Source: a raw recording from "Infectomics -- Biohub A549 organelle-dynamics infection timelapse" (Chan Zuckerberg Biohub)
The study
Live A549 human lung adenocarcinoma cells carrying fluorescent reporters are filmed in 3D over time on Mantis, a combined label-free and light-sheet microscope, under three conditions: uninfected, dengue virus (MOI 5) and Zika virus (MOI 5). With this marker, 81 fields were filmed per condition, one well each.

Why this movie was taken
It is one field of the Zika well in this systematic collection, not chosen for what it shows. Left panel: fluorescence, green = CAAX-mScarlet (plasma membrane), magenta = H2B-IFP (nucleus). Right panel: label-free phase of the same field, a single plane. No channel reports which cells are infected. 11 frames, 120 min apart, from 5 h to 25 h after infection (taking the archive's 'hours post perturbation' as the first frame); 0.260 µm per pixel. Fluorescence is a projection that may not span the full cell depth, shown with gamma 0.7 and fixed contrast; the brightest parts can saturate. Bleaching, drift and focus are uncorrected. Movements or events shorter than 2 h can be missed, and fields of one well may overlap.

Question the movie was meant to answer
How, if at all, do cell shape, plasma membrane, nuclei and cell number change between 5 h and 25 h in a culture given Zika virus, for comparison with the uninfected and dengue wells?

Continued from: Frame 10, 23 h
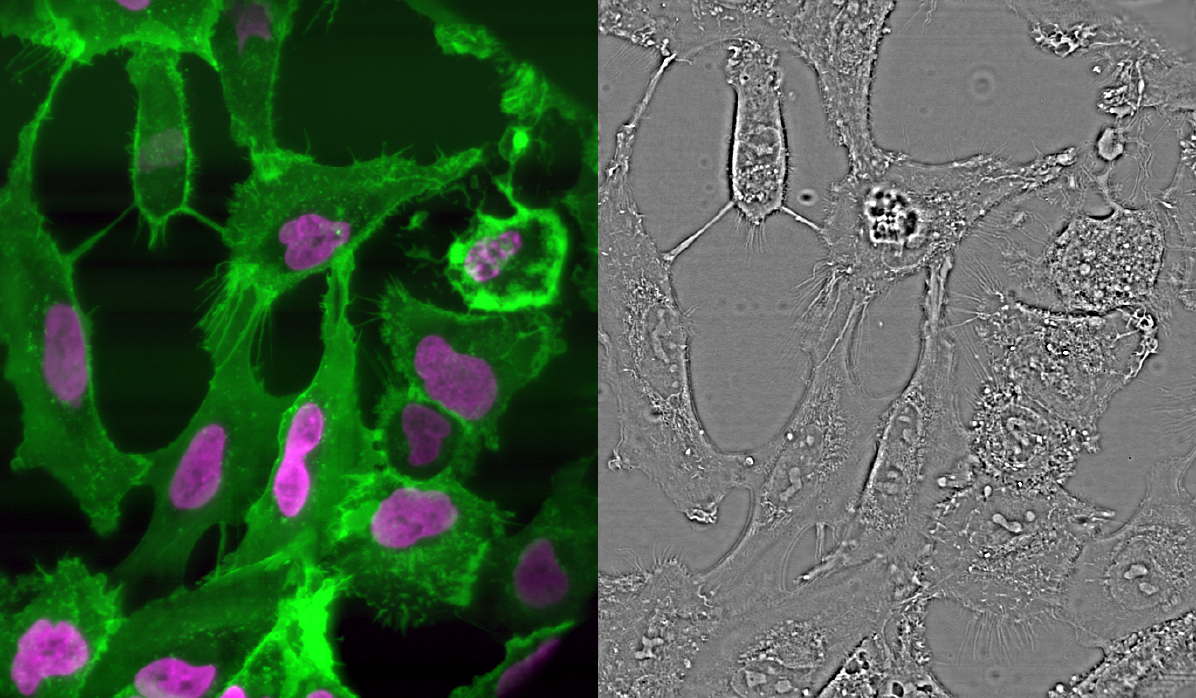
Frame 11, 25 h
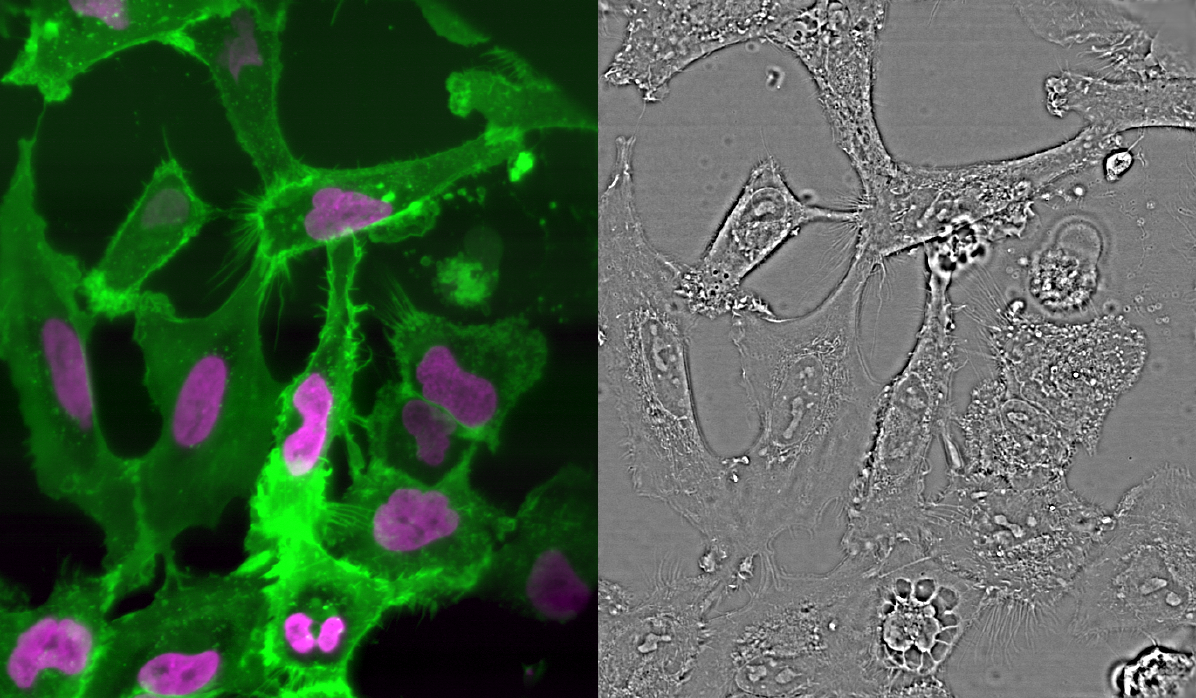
The large upper-right cell has now died, settling the question raised at 23 h. It is a shrunken, granular body beneath a smooth blister, with no distinct nuclear H2B and only patchy CAAX left, as expected if its chromatin and membranes have broken down.

A cell at the bottom, probably the vacuolated one that was entering at 23 h, has two compact, bright H2B lobes ringed by a rosette of bubbles in phase. The rosette, about 20 to 25 µm wide, lies within CAAX-labelled spread edges, and the lobes touch, with darker patches in one and no membrane between them. Large vacuoles around a lobed interphase nucleus therefore fit better than outward blebs or late mitosis; Zika can produce such vacuoles from ER [PMC6971992], but nothing here reports their origin. At the lower-right corner, the cell that was stretched out at 23 h is now a thick, refractile body with only an H2B speck and a scrap of CAAX in the projection; it is either dying or has rounded up out of range.

The old corpse has shifted to the bridging cell's margin, making engulfment less likely. Meanwhile the faint-H2B cell has turned back from the top cells into the gap between the lower-left and bridging cells, and the bright-nucleus cell has narrowed into a spiny column. Two deaths amid continued motility suggest possible late damage, but infection itself is not reported.

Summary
A549 cells move by coupling actin protrusion at one edge to adhesion release and contraction at another, and their nuclei follow and change shape. From 5 to 15 h, sparse cells repeatedly stretched, rounded and respread. The lower-left cell gave up its front and rebuilt it, and a blebbing cell at 11 h had probably recovered by 13 h. From 15 to 25 h, migrating cells formed and broke bridges across the gap, some turning back, and scattered cells became a looser, connected network.

Damage appeared against this continuing motility. One faint-H2B cell had very probably died by 17 h, leaving a granular corpse. The large upper-right cell became vesicular, collapsed at 23 h and was dead by 25 h, without distinct nuclear H2B and with patchy CAAX. Large vacuoles were visible in a cell at the bottom edge at 23 h, and at 25 h probably the same cell carried a rosette of them around two compact H2B lobes. A lower-right cell had become refractile by 25 h, its fate unknown. Most other cells remained adherent, with interphase nuclei. No unambiguous mitotic figure was captured.

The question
The movie answers this partly. Shape and membrane changed constantly and mostly reversibly (5 to 15 h), with ruffles, tethers and retraction fibres coming and going. Nuclei elongated, flattened or lobed as cells spread or narrowed. Clear loss of integrity was confined to a few cells: one by 17 h, another across 21 to 25 h, and one or two abnormal cells at 23 to 25 h. Visible nuclei rose from about 10 to about 18 at 17 h, then fell to about 14. Movement across the field edge probably explains much of this, but missed divisions cannot be excluded, so proliferation is not measured.

In three uninfected fields compared by eye, dividing cells were recognisable and no lasting refractile corpse or vacuole rosette was found. A second Zika field had several corpses by 21 h, and one dengue field had them at 25 h. Late damage is therefore compatible with infection, but not specific to Zika. These are few fields of differing density, from one well per condition, and infection was not reported.

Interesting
1. The bottom cell's rosette (23 to 25 h) could be ER-derived vacuolation, reported for Zika in other work [PMC6971992], or less likely blebs or an abnormal late mitosis, since it lies inside spread CAAX-labelled edges. Vacuoles are likely; a viral cause is uncertain. An ER-lumen reporter, viral envelope staining and faster imaging would separate these.

2. Vesicles became conspicuous in the upper-right cell before it collapsed (17 to 25 h), so their build-up might predict death. Against this, its right-of-centre neighbour also became coarsely granular and was still spread at 25 h, and focus may contribute. Scoring phase vesicles across all wells, with lysosome, lipid-droplet and ER markers plus caspase and membrane-integrity dyes, would test prediction and mechanism.

3. Several nuclei were dented around CAAX puncta. The lower-left nucleus smoothed when its cell flattened (15 to 17 h), and the upper-right nucleus lost its lobes as it widened from about 210 to 300 µm² (11 to 19 h). Low spreading tension may let the envelope fold around a Golgi or centrosomal compartment. The bright nucleus stayed waisted while stretched, so tension is not the whole story, and the cause is tentative. Golgi and centrosome markers, micropatterned spreading and myosin inhibition, in uninfected cells too, would test it.

